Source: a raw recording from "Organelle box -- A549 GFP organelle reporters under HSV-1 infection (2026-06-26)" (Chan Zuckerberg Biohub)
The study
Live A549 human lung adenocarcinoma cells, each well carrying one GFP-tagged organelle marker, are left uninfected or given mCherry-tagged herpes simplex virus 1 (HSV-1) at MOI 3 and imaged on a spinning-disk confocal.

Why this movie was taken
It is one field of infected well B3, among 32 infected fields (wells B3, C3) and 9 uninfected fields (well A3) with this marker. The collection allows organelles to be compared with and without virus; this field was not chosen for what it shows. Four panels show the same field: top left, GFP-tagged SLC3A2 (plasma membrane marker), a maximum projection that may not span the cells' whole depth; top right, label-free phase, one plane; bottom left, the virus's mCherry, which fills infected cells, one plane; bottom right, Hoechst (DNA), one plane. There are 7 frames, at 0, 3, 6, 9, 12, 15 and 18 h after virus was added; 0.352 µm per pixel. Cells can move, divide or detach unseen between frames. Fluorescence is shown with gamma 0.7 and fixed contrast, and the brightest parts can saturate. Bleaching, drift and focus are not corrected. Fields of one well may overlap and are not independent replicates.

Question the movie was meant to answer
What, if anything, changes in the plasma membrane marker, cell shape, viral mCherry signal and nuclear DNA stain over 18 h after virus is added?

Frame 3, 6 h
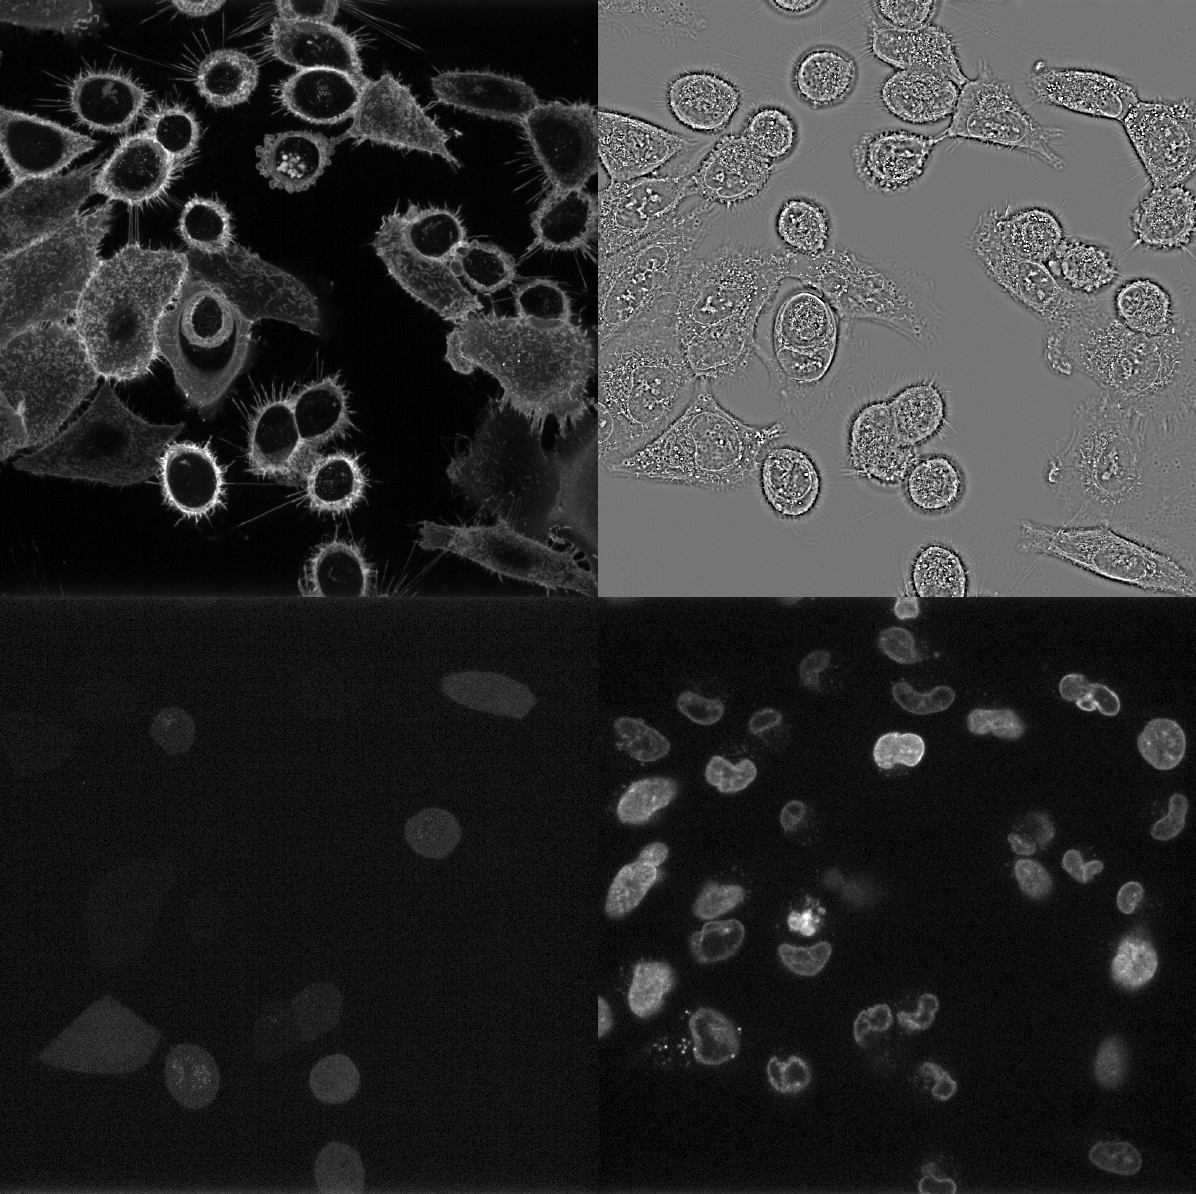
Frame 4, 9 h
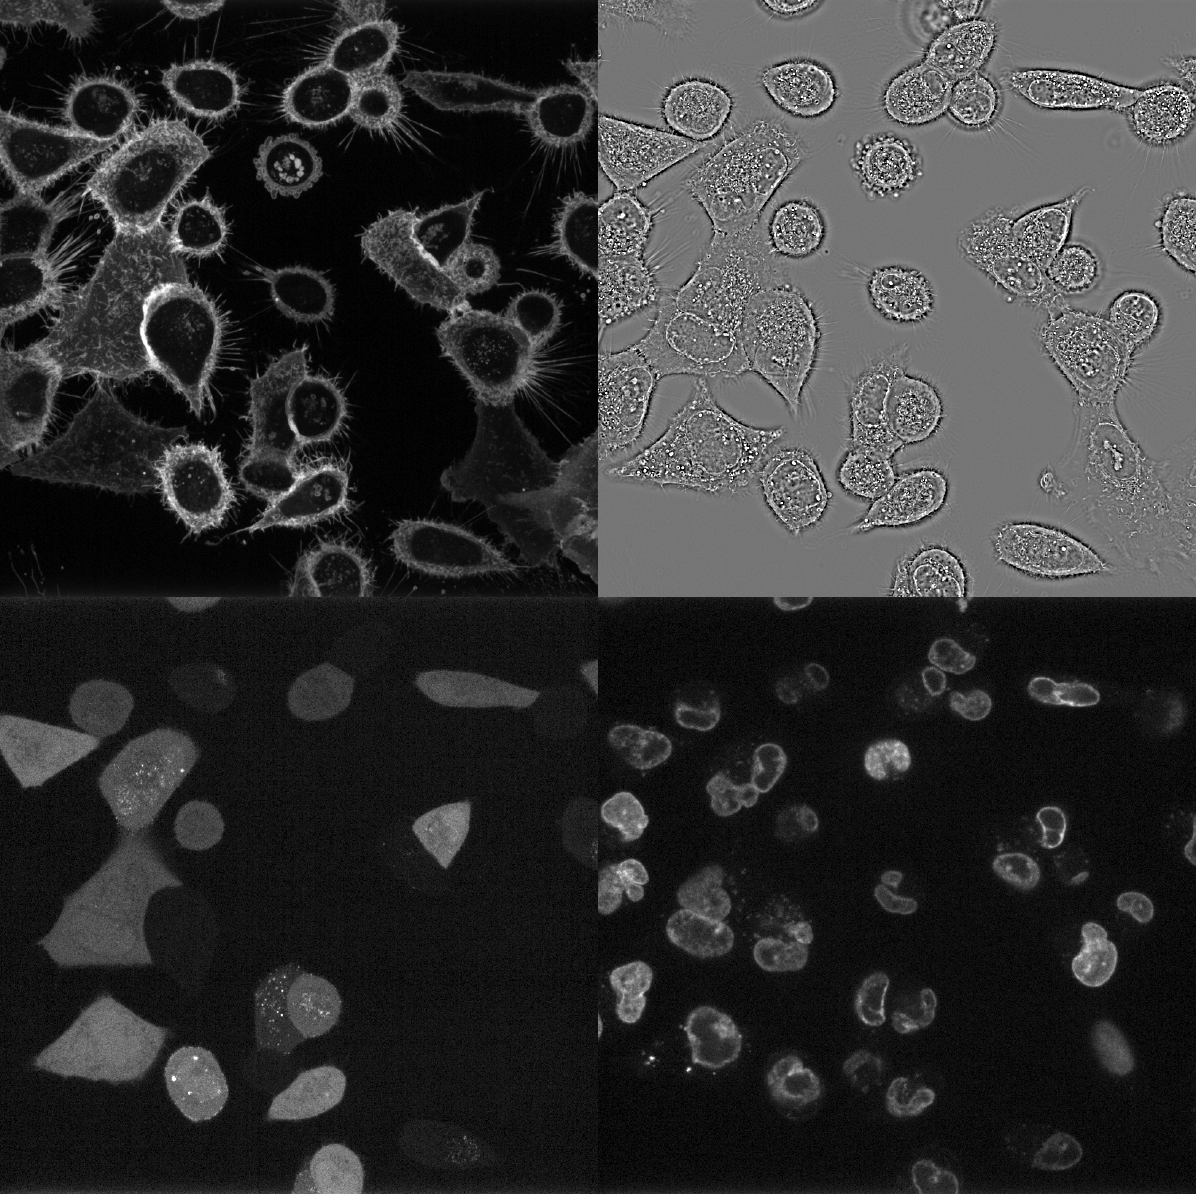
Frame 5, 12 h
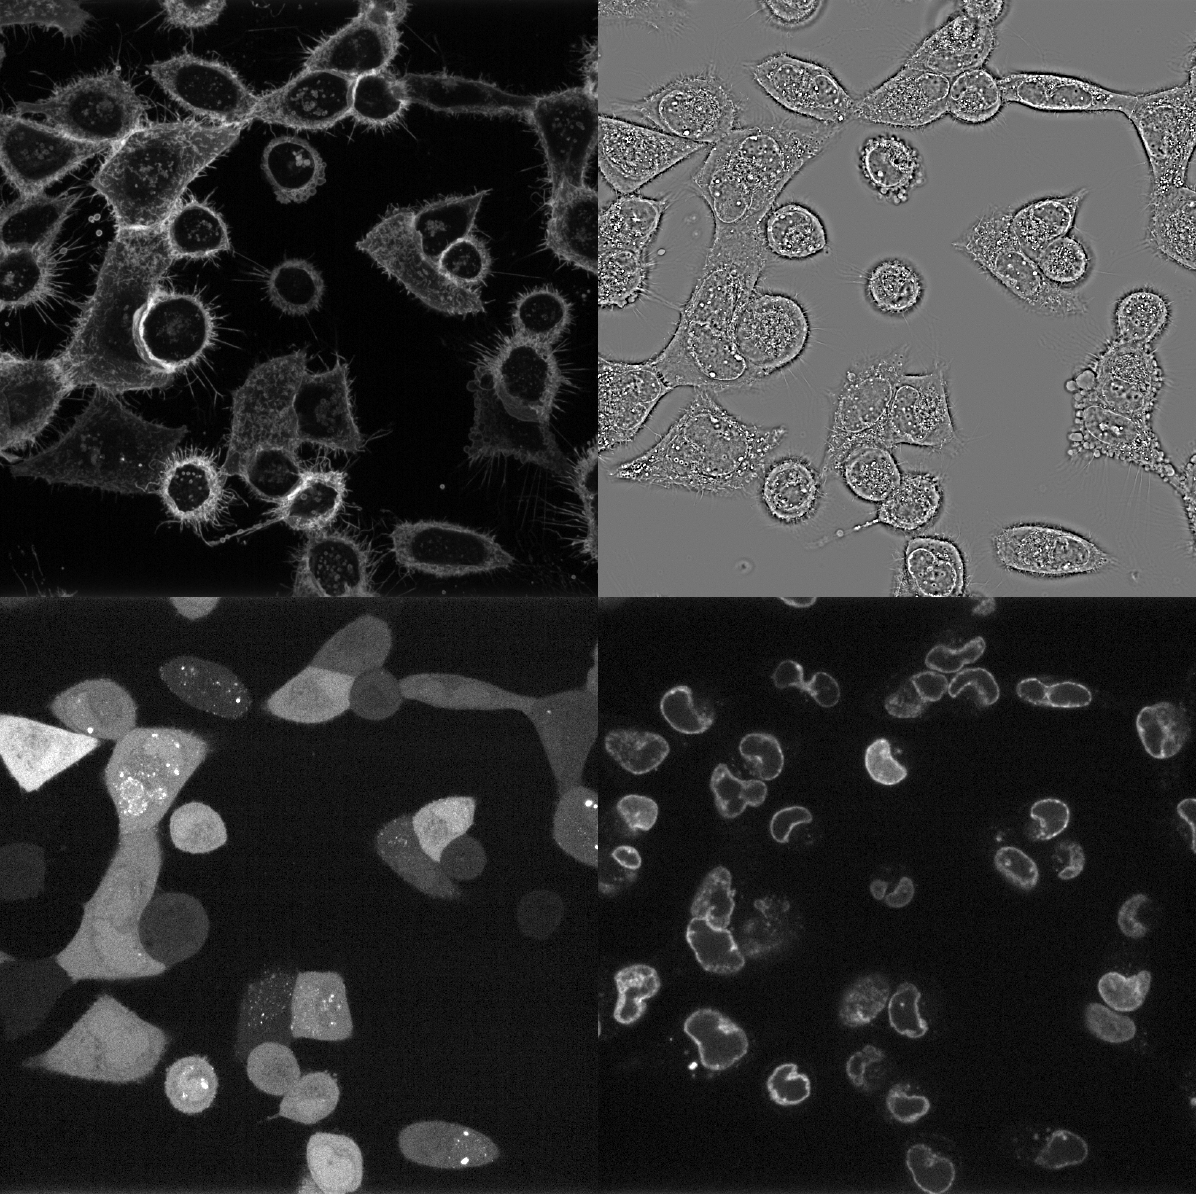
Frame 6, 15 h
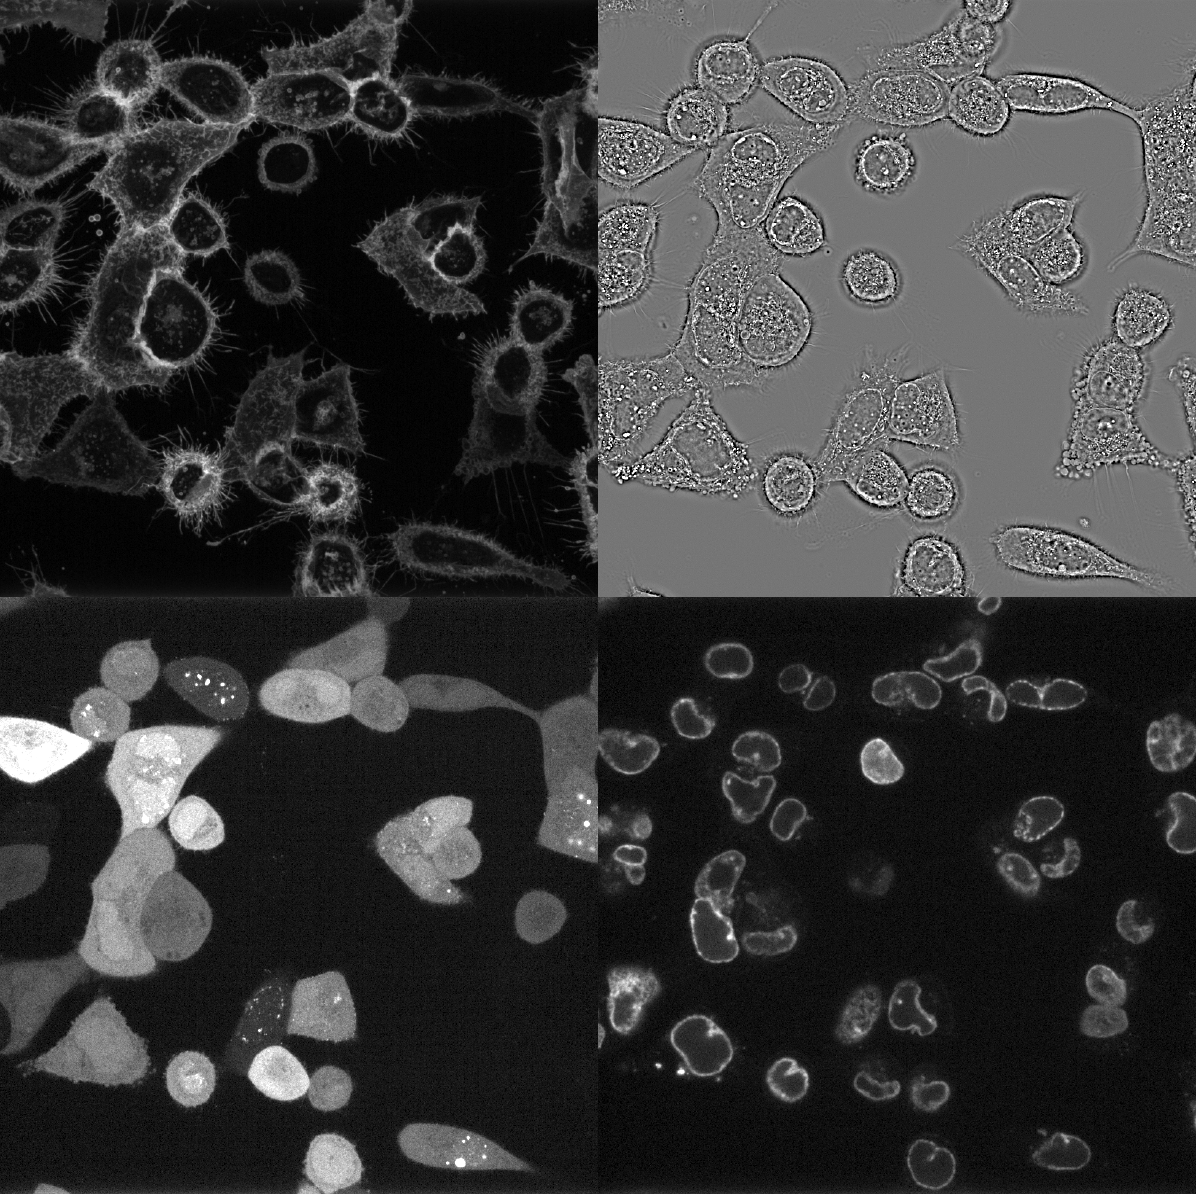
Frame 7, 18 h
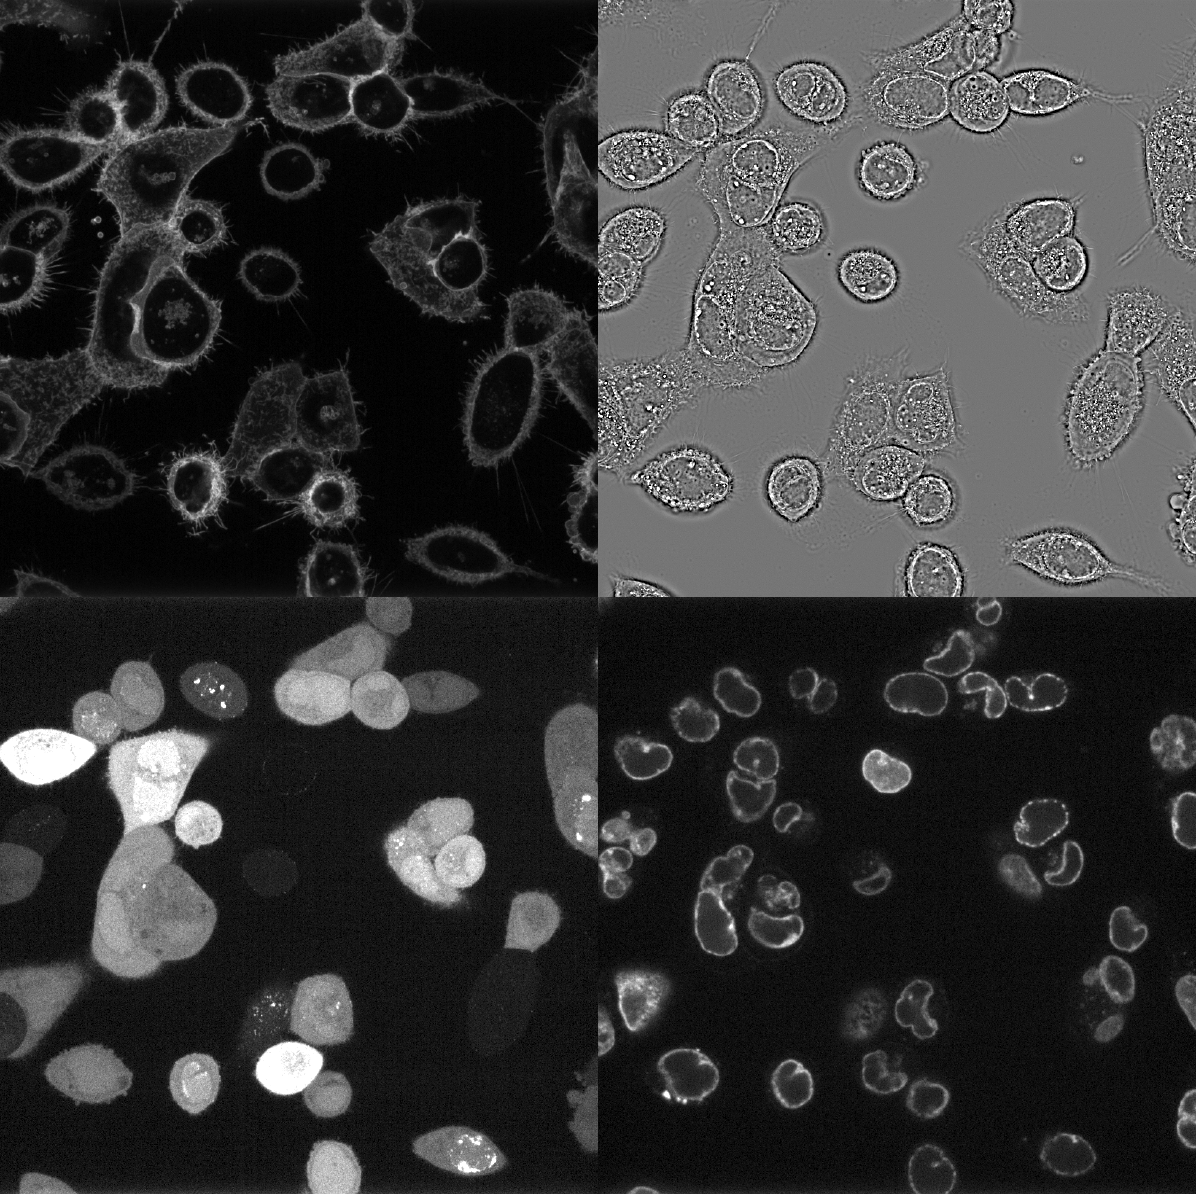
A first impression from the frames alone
A round cell with crescent DNA stays almost free of viral mCherry until a trace at 18 h. This cell is compact by about 9-12 h. Its Hoechst signal is a dim crescent at 12 h and later, like strongly positive cells, yet its mCherry is at background until a barely detectable signal at 18 h. HSV-1 replication compartments are known to push chromatin to the rim, so such DNA would normally suggest advanced infection with ample reporter. Inference: infection may proceed with the reporter silent, through early host shutoff, a defective or reporter-lacking genome, or restricted late expression. Alternatively, rounding or dying deforms the nucleus without infection. The case matters because it tests whether mCherry is a fair measure of who is infected.

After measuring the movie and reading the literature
A late-lighting infected cell with a bent nucleus
One cell in a herpes-infected dish shows no red virus signal until 18 hours, but its earlier "crescent" of DNA is a bent, still-filled nucleus, and a hollowed nucleus is first seen together with the red signal, so a slow start to infection fits better than a hidden advanced one.

What cannot be tested comes first: no viral protein or genome was stained, and there is no proper set of rounded uninfected interphase cells. This is one cell.

The reader's mCherry timing holds. The cell lies flat at 0-6 h, is round by 9 h, and equals empty background at 9, 12 and 15 h. At 18 h an even cell-wide signal stands about 10 background SDs above it, among the three lowest of 60 positive nuclei.

The DNA reading does not hold before 18 h. At 9 and 12 h the "crescent" is a bent lobe plus a small second lobe with stained interior, and both lobes are visible at 3 h in the flat cell. The edge/core ratio of 1.31-1.34 looked high against all uninfected nuclei (median 0.65), but the target is in unusually sharp focus. Equally sharp uninfected nuclei have median 1.12, 90th percentile 1.43 and maximum 1.69 (n=11). Strongly positive nuclei at 12 h have median 2.13. A hollow nucleus, 2.31, is first seen at 18 h with the mCherry; that value survives two of three cut-offs at fine blur, the third breaking the rim. At 15 h the DNA is blurred, so the order within 12-18 h is unknown.

A slow or late infection is therefore enough. Dark nuclei in this field decline from 27 of 27 at 3 h to 1 of 20 at 18 h, and a second position also turns positive only at 18 h. Late entry, slow activation and spread from neighbours cannot be separated.

Could mCherry miss advanced infections in general? Across four infected fields, 1 of 104 nucleus-frames that were truly dark by the uninfected 99th percentile at 6-18 h was hollow, and it was lost afterwards. With a looser cut-off, 10 dark nuclei with some edge could be followed: 6 turned positive in the next frame, 2 after two frames, the target at 18 h, and the blebby cell never; 8 others were lost. Several of the hollow ones were already faintly red. A short lag between chromatin change and visible reporter remains possible, but focus explains part of the modest ratios.

The nearest opened paper, PMC5671993, reports reporter onset differing by more than 3 h between cells at MOI 5. Chromatin marginalization with replication-compartment growth is described in PMC6832731. No new biology is shown. A decisive test would be frequent z-stacks with ICP4 or ICP8 staining and rounded uninfected controls.

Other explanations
1. Early infection by 9-12 h with chromatin change ahead of visible reporter: about 12%. For: 10 different dark nuclei with ratio >=1.3 at 6-12 h (cut-off 12) could be followed; 6 were positive in the next frame, 2 after two frames, the target only at 18 h, the blebby cell never. Against: 8 further nuclei were lost; four of the five with ratio >=1.7 at 6 h or the single one at 12 h already had faint mCherry (6.5, 6.5, 11.0, 9.5), above the uninfected 99th percentile, one did not (1.1); sharp uninfected nuclei reach the same modest ratio.
2. Advanced infection with a silent or reporter-lacking genome: about 3%. Against: stained interior at 9-12 h, reporter does appear, and hollow-but-dark nuclei are 1 of 104.
3. Dying or uninfected cell: about 2%. Against: even mCherry at 18 h, no blebbing or condensed DNA. The blebby cell above it is different: bright filled DNA, only peripheral red specks at 15-18 h.
4. Focus or plane effect hiding mCherry: about 3%. The 9 and 12 h nuclei are in sharp focus, making this unlikely there; 15 h is weaker because Hoechst is blurred.
Rounding and focus account for how the crescent looks and are part of the best explanation, not a separate rival.

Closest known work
Nearest: PMC5671993 (passages opened): mCherry HSV-1, Vero cells, MOI 5, single-cell reporter onset differs by more than 3 h, mostly 100-300 min. Same: asynchronous reporter onset at similar MOI. Differs: cell type, faster, followed to 12 h, no chromatin measure in the passages read.
PMC10901367 (opened): dual-reporter HSV-1 in single neurons; reporter onset varies with dose.
PMC6570482 (opened): variable timing and abortively infected cells with low viral transcripts, fibroblasts.
PMC6832731 (opened): gradual chromatin marginalization concurrent with replication-compartment growth; enlarged compartments after 4 h in Vero, 7.5 h in B cells.
PMC7948757 (opened): two-reporter staging; rounding at late stages.
PMC5378911, PMC5473834 (abstracts only): chromatin marginalization.
Left as new: only this late example in A549, which is of little weight.

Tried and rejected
Convex-hull rim index: inflated by bent or touching nuclei; replaced by a true-mask edge/core ratio, which separates positives at 18 h (median 2.43) from uninfected nuclei (0.65).
My first comparison with all uninfected nuclei made the target's 1.31-1.34 look exceptional; matching for sharpness removed most of that.
Lobed outline as a cause of high ratio: not supported; uninfected low-solidity nuclei have a maximum of 0.92 (n=23), and the high uninfected ones have higher solidity (0.93-0.97).
Cut-off of 12 for "dark" was arbitrary; rechecked with the uninfected 99th percentile, 5.62.
Uninfected rounded control: the round cell checked in A_3_3 was at metaphase; domed interphase cells in A_3_0 had filled nuclei with ratios up to 1.69, too few for a matched test.
Automatic links lost many cells over 3 h gaps and may err.
Mean signals come from single 8-bit, gamma-coded planes; gamma was undone, but signal below the black point cannot be recovered. GFP, the only projected channel, served for outlines and empty areas. Projection did not create the DNA or mCherry result; single-plane focus does affect the edge ratio.

